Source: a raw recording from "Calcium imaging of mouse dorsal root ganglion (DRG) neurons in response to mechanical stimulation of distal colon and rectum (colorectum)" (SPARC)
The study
The authors keep mouse colorectum, spinal nerves and dorsal root ganglia (DRGs) connected ex vivo and image sensory neurons while stimulating the colorectum mechanically (distension, mucosal shear) and then chemically, to characterise colorectal afferents and locate them among the DRGs.

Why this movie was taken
It is one of many recordings across ganglia and mice, and was not chosen for what it shows. It films the L5 DRG of mouse 20200624 (female, 18.2 weeks, saline group). VGLUT2 neurons express the calcium sensor GCaMP6f (brighter when calcium rises). The stimulus, read from the file name, is probably graded colorectal distension (15 to 60 mmHg); onset times are not recorded. Only a small share of a ganglion's neurons serve the colon. Top: widefield fluorescence, reduced in size. Bottom: the same field, aligned, showing each spot's rise over baseline relative to its surroundings (black none, white 6%), lightly smoothed in space and time. It hides field-wide changes; focus shifts, movement or drifting debris can also light it up, and rings or crescents on tissue shifts are probably dust. There are 175 frames over about 35 s (timing inferred from this mouse's other recordings), one in 12 of 2100 kept, so brief events can be missed. Scale not recorded.

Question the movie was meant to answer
Do any neurons in this ganglion change their calcium signal during the recording, and if so, where and when?

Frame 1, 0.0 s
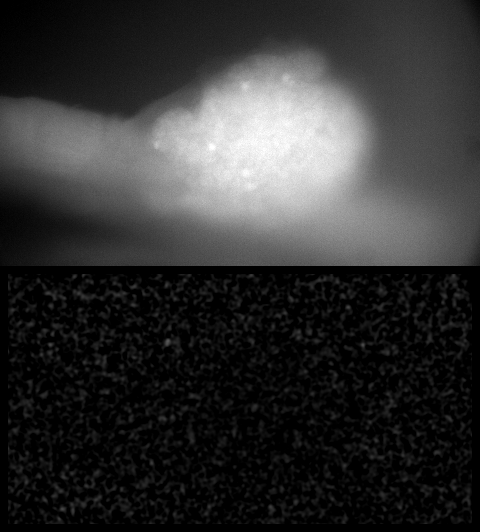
The L5 dorsal root ganglion holds the cell bodies of sensory neurons whose axons run out to peripheral tissue and centrally toward the spinal cord. The ganglion is the bright swelling here, with a paler nerve or root trunk leaving from one end. Normally, stretching the gut wall opens mechanically gated channels in colorectal endings. The resulting spikes travel along the spinal nerve and can invade the soma, where voltage-gated calcium channels admit calcium and GCaMP6f brightens. The preparation keeps that path intact, so distension, probably graded from 15 to 60 mmHg, should pick out the few colonic afferents among many neurons serving other targets.

At the start the ganglion appears quiet. Its broad glow is resting GCaMP6f fluorescence pooled from many VGLUT2 neurons at different depths, plus scattered light and autofluorescence. A few somata stand out, mostly along the margins and in the small lobe beside the nerve. That brightness could mean more sensor, a shallower position or higher resting calcium, and one frame cannot separate these. The map of rise over baseline shows only faint speckle across tissue and bath alike. Its clearest spot falls off the ganglion, above the nerve, so it is unlikely to be a neuron. No soma yet shows a convincing calcium rise.

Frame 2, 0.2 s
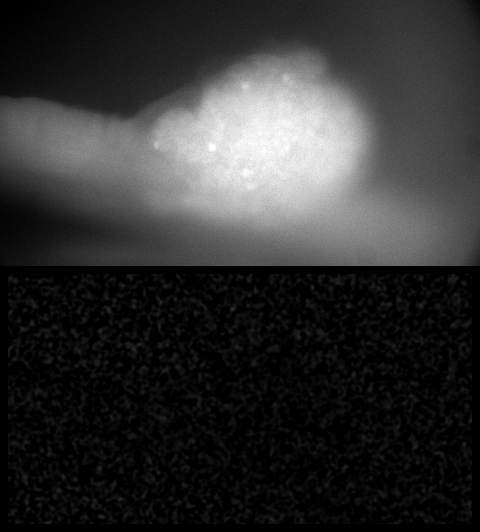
The ganglion stays quiet: no soma raises its calcium over these 0.2 s, and the same few bright cell bodies along the margins and in the small lobe keep their place and brightness. The spot above the nerve, off the ganglion, has already gone. In somata, GCaMP6f signals typically take some hundreds of milliseconds or more to decay, so so brief a flicker outside the tissue fits noise or a passing particle better than a neuron.

The speckle in the map is now fainter and still no stronger over the ganglion than over the bath, so it gives the noise floor that a real response must exceed. The steady bright somata probably differ in sensor level, depth or resting calcium rather than in ongoing firing, although slow or very sparse activity could not be seen over so short an interval. Whether distension has begun cannot be told from this silence.

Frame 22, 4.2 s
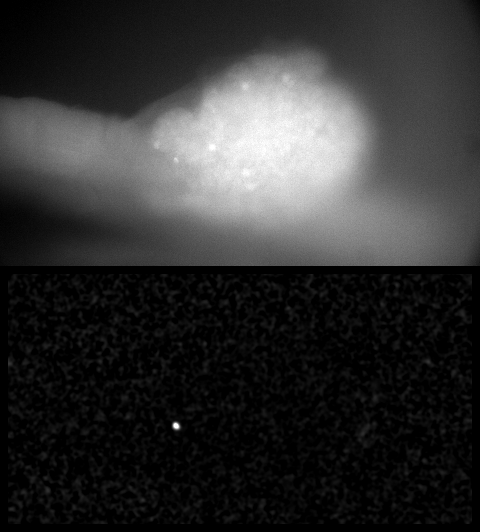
One sensory neuron has begun to raise its calcium, the first convincing response in this ganglion. Its soma lies where the nerve joins the ganglion, just below the small lobe, and did not stand out at rest. Its GCaMP6f signal appears faintly at 2.8 s, crests at 3.2 to 3.4 s and partly falls away by 3.8 s. It then jumps to the map's ceiling by 4.0 s, when the soma is about 10% brighter in the plain fluorescence. A compact, soma-sized spot brightening in one place, while neighbouring somata stay steady, argues against a focus shift or drifting debris.

A small rise that decays before a much larger one suggests a few scattered spikes followed by a dense volley, each spike admitting calcium through voltage-gated channels. In an earlier study of this preparation a single spike usually raised somatic GCaMP6f by more than 3% [PMC6513768], so the opening rises could be as little as one or two spikes. A colonic afferent recruited by rising distension would fit, but without an onset time, spontaneous firing remains possible. The other bright somata still show no rise, so their resting brightness did not predict activity.

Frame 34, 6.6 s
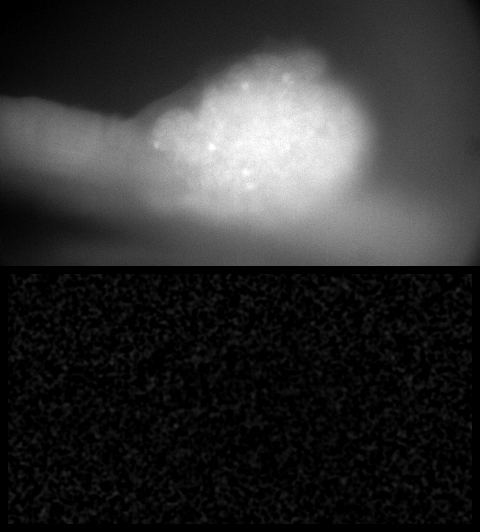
The responding neuron has nearly returned to its resting calcium, so its bout of activity lasted only about three to four seconds. Its soma at the nerve junction stays at or above the map's 6% ceiling through 4.6 s, dips by 5.0 s, recovers by 5.4 s, then fades steadily to a trace by 6.6 s. The dip and recovery suggest at least two bursts of spikes, with calcium partly cleared between them. The final fall over about a second fits firing that stopped or slowed sharply, while pumps and probably mitochondria removed calcium and GCaMP6f released it.

A signal that rises, rebounds and decays at one fixed, soma-sized spot strengthens the case for a neuron over drifting debris. No neighbour joins in. If distension is under way, this could be a rapidly adapting afferent answering a change in stretch; brief spontaneous bursting fits equally well. Sustained firing at a constant high rate now looks unlikely.

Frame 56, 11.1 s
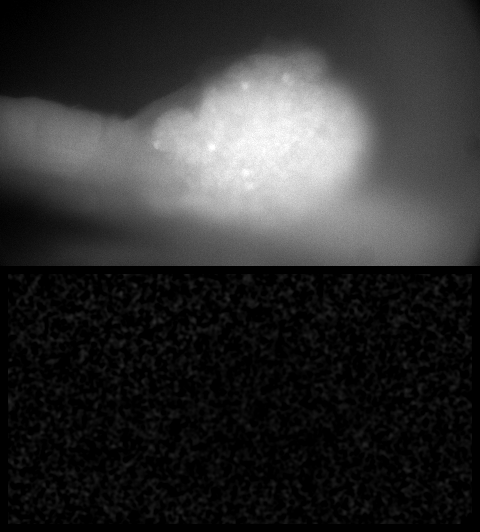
The ganglion has fallen quiet again. The neuron at the nerve junction loses its last trace of raised calcium by 7.4 s and does not fire detectably again through 11.1 s. Its soma has cleared the load back to baseline, with no lingering plateau, so its pumps and buffers appear to have kept up with the bout. No other soma rises above the speckle, which is no stronger over the ganglion than over the bath, and the resting bright cells hold steady.

About four seconds of silence makes regular, closely spaced bursting less likely, but one isolated bout still fits either a response to changing stretch or occasional spontaneous firing. If distension is being held, this neuron has adapted and no slowly adapting afferent in view is firing strongly enough to detect. The pressure may equally have been released, or not yet applied. Deep neurons, or weak signals diluted by out-of-focus glow, could stay hidden.

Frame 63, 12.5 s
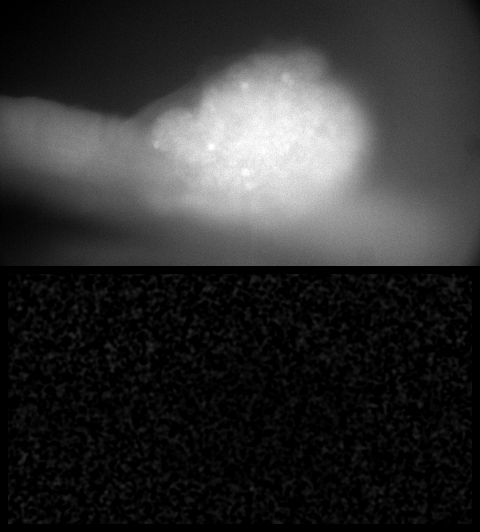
The ganglion stays silent through 12.5 s. The neuron at the nerve junction has now gone about five seconds without another detectable calcium rise, no other soma joins it, and the resting bright cells hold steady. The map's speckle changes from moment to moment without building up at any soma.

The speckle is slightly weaker over the ganglion than over the bath, probably because brighter tissue gives proportionally less photon noise. A strong bout in a shallow neuron should therefore have shown. Pooled glow from deeper cells would still dilute a weak response, and single spikes could be missed.

The longer pause makes frequent spontaneous bursting a little less likely for this neuron. It does not separate an adapted response to stretch from rare spontaneous firing, and a steady or absent distension could both leave the ganglion this quiet.

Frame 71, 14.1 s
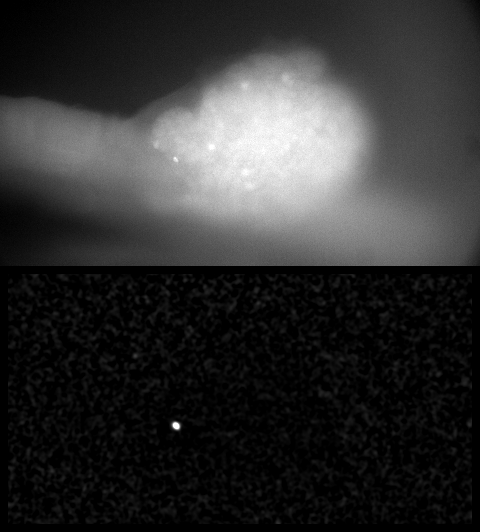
The neuron at the nerve junction appears to be firing again, about ten seconds after its first bout began. Its soma is silent through 13.3 s, shows a clear partial rise at 13.5 s and reaches the map's 6% ceiling by 13.7 s, climbing on to about 18% over baseline in the plain fluorescence at 14.1 s, against about 14% at the first bout's peak. It stands out there as a small, slightly elongated point just below the small lobe. Recurrence at the same site makes passing debris still less likely. The point covers less than half the area of the resting bright somata, so it could be a small neuron or only part of a cell.

This onset goes straight to a large load within about half a second, without the small stuttering rises that opened the first bout, suggesting a dense volley of spikes from the start. The earlier bout therefore did not leave the cell unresponsive. A new distension step, a gut contraction or intermittent spontaneous bursting could each drive it. No other soma joins convincingly, so activity remains confined to one visible cell.

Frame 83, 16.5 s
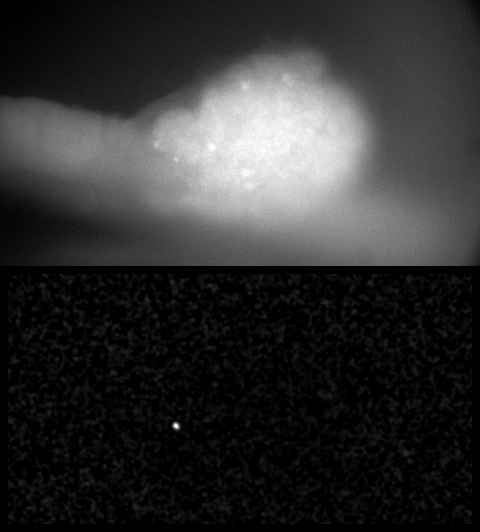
The neuron at the nerve junction lets its calcium fall most of the way and then takes in a fresh load, so its second bout, like its first, comes in more than one burst. Its signal holds near 16 to 18% over baseline until 14.5 s, dips, recovers to about 15% at 15.1 s, and stays at the map's ceiling until 15.5 s. It then dims to about 4% at 16.1 s and jumps to about 10% at 16.3 s, still bright at 16.5 s. GCaMP6f cannot brighten while calcium is only being cleared, and neighbouring somata do not change, so both upturns probably mark renewed spiking before the soma had emptied.

The last jump need not be many spikes, since one usually raised somatic GCaMP6f by more than 3% in an earlier study of this preparation [PMC6513768]. The bout has already lasted about three seconds. The repeated pattern suggests clustered firing, either generated by the neuron itself or driven by fluctuating wall tension, such as contractions during distension. Without a pressure trace these cannot be separated. No other soma joins in, which argues against a strong stimulus recruiting many visible afferents.

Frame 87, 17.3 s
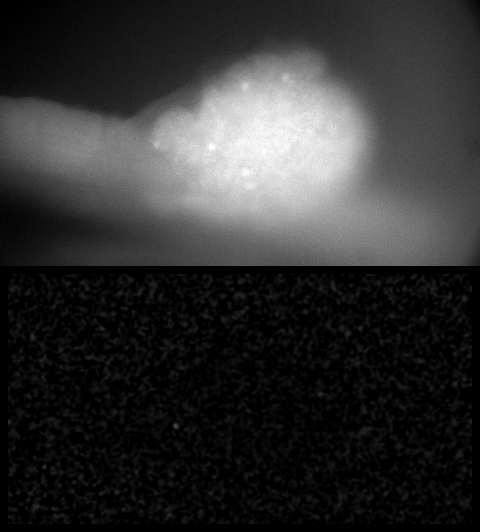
The neuron at the nerve junction is clearing its calcium, and its second bout appears to be ending. After the rebound at 16.3 s its GCaMP6f signal falls without another upturn, to roughly a third of the map's ceiling by 17.3 s, and the soma is lost again in the plain fluorescence. A smooth fall with no new rebound suggests that firing stopped or slowed sharply soon after the last burst, leaving pumps and probably mitochondria to remove the load while the sensor releases it.

This decay has a time constant of about 0.6 s, close to that of the fall that closed the first bout, so the cell's clearance shows no obvious slowing with repeated activity. Both bouts have run about four seconds and included a dip and rebound, which hints at a stereotyped pattern, perhaps repeated gut contractions or an intrinsic bursting rhythm. Two bouts are too few to establish a rhythm. No other soma rises convincingly above the speckle.

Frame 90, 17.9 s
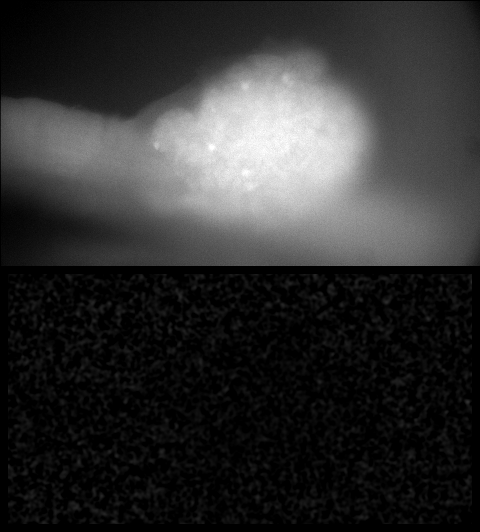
The neuron at the nerve junction finishes clearing its second calcium load, so this bout, like the first, ends in a return to baseline rather than a plateau. Its GCaMP6f signal continues down from about a third of the map's ceiling at 17.3 s, is barely above the speckle at 17.5 and 17.7 s, and cannot be told from it at 17.9 s. From the last rebound at 16.3 s, the fall takes roughly 1.6 s with no clear upturn, which fits extrusion and buffering of calcium plus the sensor's own unbinding, with little or no further spiking. A few isolated spikes could still be hidden in the noise.

No other soma takes over as this one falls silent, and the resting bright cells hold steady. The return to quiet leaves the cause open: a passing change in wall tension and a self-terminating intrinsic burst would both end this way.

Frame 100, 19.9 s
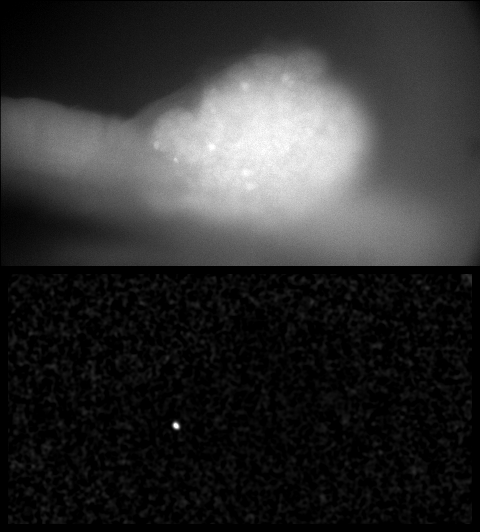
The neuron at the nerve junction starts a third bout, only about a second and a half after its calcium last fell to baseline. Its soma is silent through 19.3 s, shows a clear partial GCaMP6f rise at 19.5 s and reaches the map's ceiling by 19.9 s, when it again stands out in the plain fluorescence. This rise is about as fast as the second, which suggests another dense opening volley of spikes admitting calcium faster than the cell clears it.

Bout onsets were first about eleven seconds apart and are now about six, so the neuron keeps no fixed rhythm so far. The shorter gap weakens my 12.5 s suggestion that frequent spontaneous bursting was less likely. Rising distension or more frequent gut contractions could also bring bouts closer together. No other soma joins: a faint streak across the far side of the ganglion at 18.3 to 18.5 s is elongated and fleeting, more like drifting debris or tissue movement than a cell.

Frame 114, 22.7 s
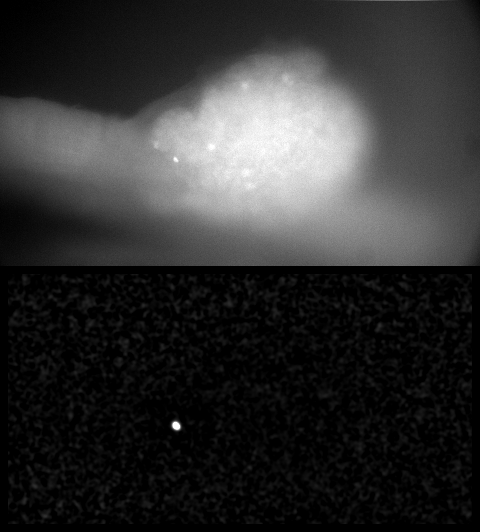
The neuron at the nerve junction now holds its calcium high and probably keeps adding to it, making this third bout its strongest so far. Its GCaMP6f signal stays at the map's ceiling from 19.9 to 22.7 s. After little change at 20.3 s, the saturated spot widens from 20.9 s and the soma becomes the most conspicuous point in the plain fluorescence. The first two bouts sagged within about a second of reaching the ceiling. Here calcium entry has matched or outpaced clearance for nearly three seconds, which suggests denser or more continuous spiking, although the ceiling could hide modest dips.

This weakens my 6.6 s view that sustained firing was unlikely, and my later idea of a stereotyped bout. A stronger or steadier stretch could drive it, as could longer spontaneous firing. The other bright somata do not brighten with it, and some look slightly fainter, so a shared focus gain is an unlikely explanation. Activity remains confined to one visible neuron.

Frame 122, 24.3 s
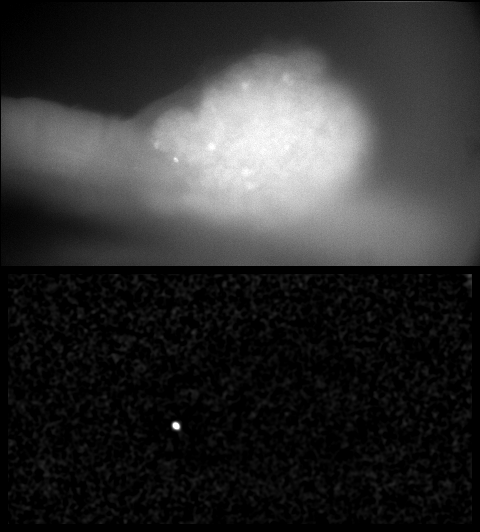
The neuron at the nerve junction keeps its calcium high for most of another 1.6 s but has now passed its peak. Its GCaMP6f signal stays at the map's ceiling throughout, so this third bout has now held there for over four seconds, about as long as each earlier bout lasted in full. In the plain fluorescence the soma stays at 22 to 24% over baseline until 23.9 s, then drops to about 17% by 24.3 s. Calcium clearance has begun to outpace entry. The drop is slower than the falls that closed the earlier bouts, so firing has probably slowed rather than stopped, although a full sensor or a large calcium load could also slow it.

A sag after a long hold fits an afferent adapting to a held stretch, or a long spontaneous burst winding down. The other bright somata keep their brightness, so focus or movement is unlikely to explain the dimming. No other soma rises above the speckle, so any stimulus present still recruits only this one visible neuron.

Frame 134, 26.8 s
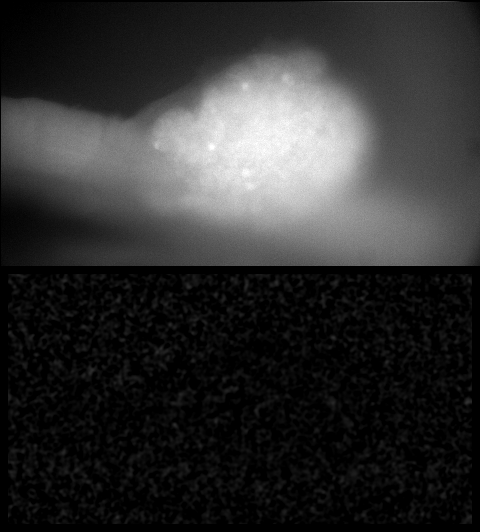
The neuron at the nerve junction ends its longest bout, about seven seconds after it began, and clears almost all of the calcium it took in. Its GCaMP6f signal ticks up slightly at 24.7 s while still at the map's ceiling, then narrows through 25.1 and 25.5 s, drops to a partial signal at 25.9 s and barely exceeds the speckle by 26.8 s, when the soma is also lost in the plain fluorescence.

The small upturn needs fresh calcium entry, so some spikes probably still arrived as the bout wound down. The fall from 25 s is also slower than after the earlier bouts, with a time constant near 0.9 s against about 0.6 s. Firing that tapered off, rather than stopping at once, would explain both, although a large load taken up and slowly released by mitochondria could also slow the fall. The larger load leaves no obvious plateau, so clearance was not overwhelmed. Release of a stretch, adaptation or a self-terminating burst could each end firing this way. No other soma responds.

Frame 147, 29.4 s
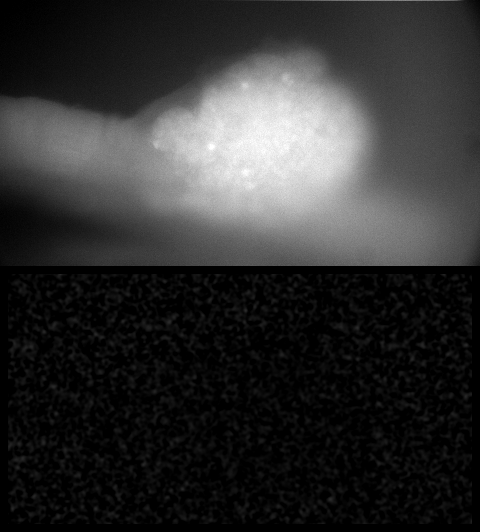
The neuron at the nerve junction fires once more, briefly, almost as soon as its long bout has cleared. From a trace at 26.8 s its GCaMP6f signal is slightly higher at 27.2 s, bright and compact at 27.6 s, faint again by 28.2 s and lost in the speckle from 28.6 to 29.4 s. In the plain fluorescence the soma shows as a small point only near that peak. A rise and fall within about 1.5 s, with no rebound, fits one short cluster of spikes followed by clearance, a much smaller load than the seven-second bout delivered.

The silence I inferred at 26.8 s was therefore only a pause, and the cell was still excitable after its heaviest activity. This could be a late burst of the third bout or a separate fourth event, driven by a small change in wall tension or by residual excitability. Activity this variable argues further against a stereotyped bout. No other soma responds.

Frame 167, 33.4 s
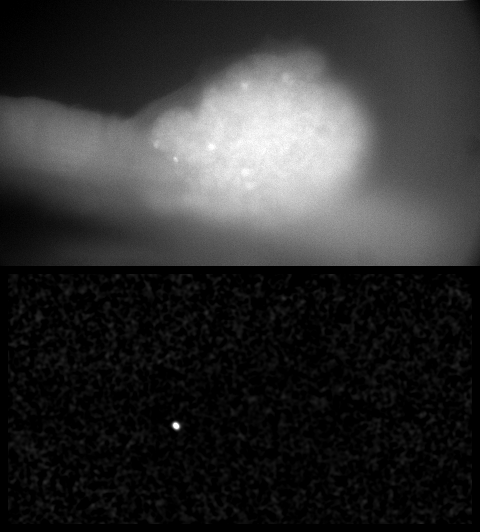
The neuron at the nerve junction begins another bout after more than three seconds of silence. Its GCaMP6f signal cannot be told from the speckle through 32.0 s, then jumps by about 5% at 32.2 s and sags to about 2% by 32.6 s. A second, larger rise follows at 32.8 s, reaches the map's ceiling by 33.0 s and widens by 33.4 s, when the soma again stands out in the plain fluorescence at about 13% over baseline. A small rise that partly clears before the main load suggests one or a few spikes first and a dense volley about half a second later. That resembles the opening of the first bout more than the direct climbs of the second and third.

Successive onsets, counting the short event near 27 s, are now roughly eleven, six, eight and five seconds apart, so the cell fires repeatedly but irregularly. Response size does not grow steadily either, since the brief event followed the strongest bout. A simple staircase of distension would not readily explain that; gut contractions during distension or intermittent spontaneous bursting fit better. No other soma responds, so activity stays confined to this one visible neuron.

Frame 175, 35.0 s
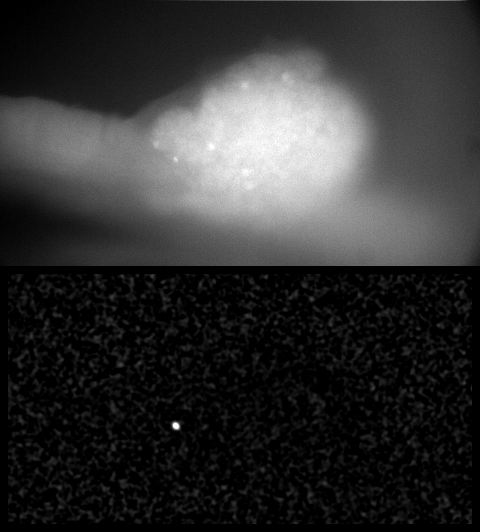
The neuron at the nerve junction still holds raised calcium when the recording ends, so its latest bout is unfinished. Its GCaMP6f signal stays at the map's ceiling from 33.4 to 35.0 s, but the plain fluorescence shows that this is not a steady hold. The soma climbs to about 20% over baseline at 34.0 s, drops to about 11% by 34.6 s and turns up again to about 14% at 34.8 to 35.0 s. Firing therefore probably paused or slowed, then resumed, giving the same dip and rebound as in the first two bouts. The peak lies above those of the first two bouts and below that of the third.

No other soma joins: the stronger speckle at 35.0 s covers tissue and bath alike, probably because smoothing has fewer frames to average at the end. Over the whole recording, one visible neuron fires in repeated, irregular bouts while the other bright somata stay steady. That fits a single colonic afferent following changing wall tension, or a spontaneously bursting cell; a pressure trace would be needed to decide.

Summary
The L5 ganglion houses sensory neuron somata. When spikes travelling from peripheral endings invade a soma, voltage-gated channels normally admit calcium and GCaMP6f brightens; pumps and buffers then clear it. Here one neuron, where the nerve joins the ganglion below the small lobe, repeatedly loads and clears calcium while the rest of the visible ganglion stays quiet. It is silent at first, shows small rises from 2.8 s, jumps to the map's 6% ceiling by 4.0 s and clears by 7.4 s. A second bout runs from about 13.5 to 17.9 s; both dip and rebound, suggesting clustered spikes. The third, from 19.5 to 26.8 s, is the longest and strongest, reaching at least 24% over baseline in the plain fluorescence against about 14% and 18% before. A brief event follows at 27.2 to 28.2 s. Another bout opens with a small rise at 32.2 s, peaks near 20% at 34.0 s, dips, rebounds and is unfinished at 35.0 s. Onsets are irregular, about five to eleven seconds apart. The resting bright somata stay within about 1.5% of baseline, with no sustained rise.

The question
Yes: one neuron clearly changes its calcium signal, at the junction of nerve and ganglion. The movie answers whether, where and when clearly for this cell. It is at baseline at 0.0 and 11.1 s, clearing its second load at 17.3 s, and at the map's ceiling at 24.3 and 35.0 s, when its soma also stands out in the plain fluorescence. Return to one compact spot, with neighbours steady, argues against drifting debris or a focus shift. The answer is only partial for the whole ganglion, because weak, deep, very brief or field-wide responses could be missed. Without pressure timing, the movie cannot show that distension caused the activity. A separate recording of the same field, labelled as mucosal shear, weakens that link: the same spot is already bright at its start, fires in further bouts until about 17 s, then stays silent for the remaining 18 s or so.

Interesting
1. The neuron fires in irregular bouts, several with rebounds inside them, and is active in both the distension and the shear recording. It could be following gut contractions, answering both stimuli, or bursting on its own. In an earlier study only 7 of 791 colorectal afferents were in L5, and all seven answered noxious distension but not shear [PMC6513768], so this may not be a colonic afferent. The pattern is clear; its cause is unknown. Synchronised pressure and gut-motion records, then blocking contractions or conduction from the colon, would separate these.

2. The active soma is small and inconspicuous at rest, lighting up less than half the area of the resting bright somata, which stay steady. It may be a small-diameter afferent with low resting calcium, or only part of a cell; the bright cells may simply hold more sensor. I am moderately sure of the contrast, not of identity. Optical sections, colonic retrograde tracing and a final potassium depolarisation would test this.

3. Calcium falls with a time constant near 0.6 s after the first, second and brief events, which fits the return to baseline within one to two seconds reported for GCaMP6f in such somata [PMC6513768]. After the longest bout it is nearer 0.9 s, with a small upturn at 24.7 s, so firing probably tapered off; slower clearance of a large load is the alternative. The cell fires again almost at once, so excitability seems robust. I am moderately confident. Traces from all 2100 frames, with evoked spike trains and pump or mitochondrial blockers, could measure clearance.

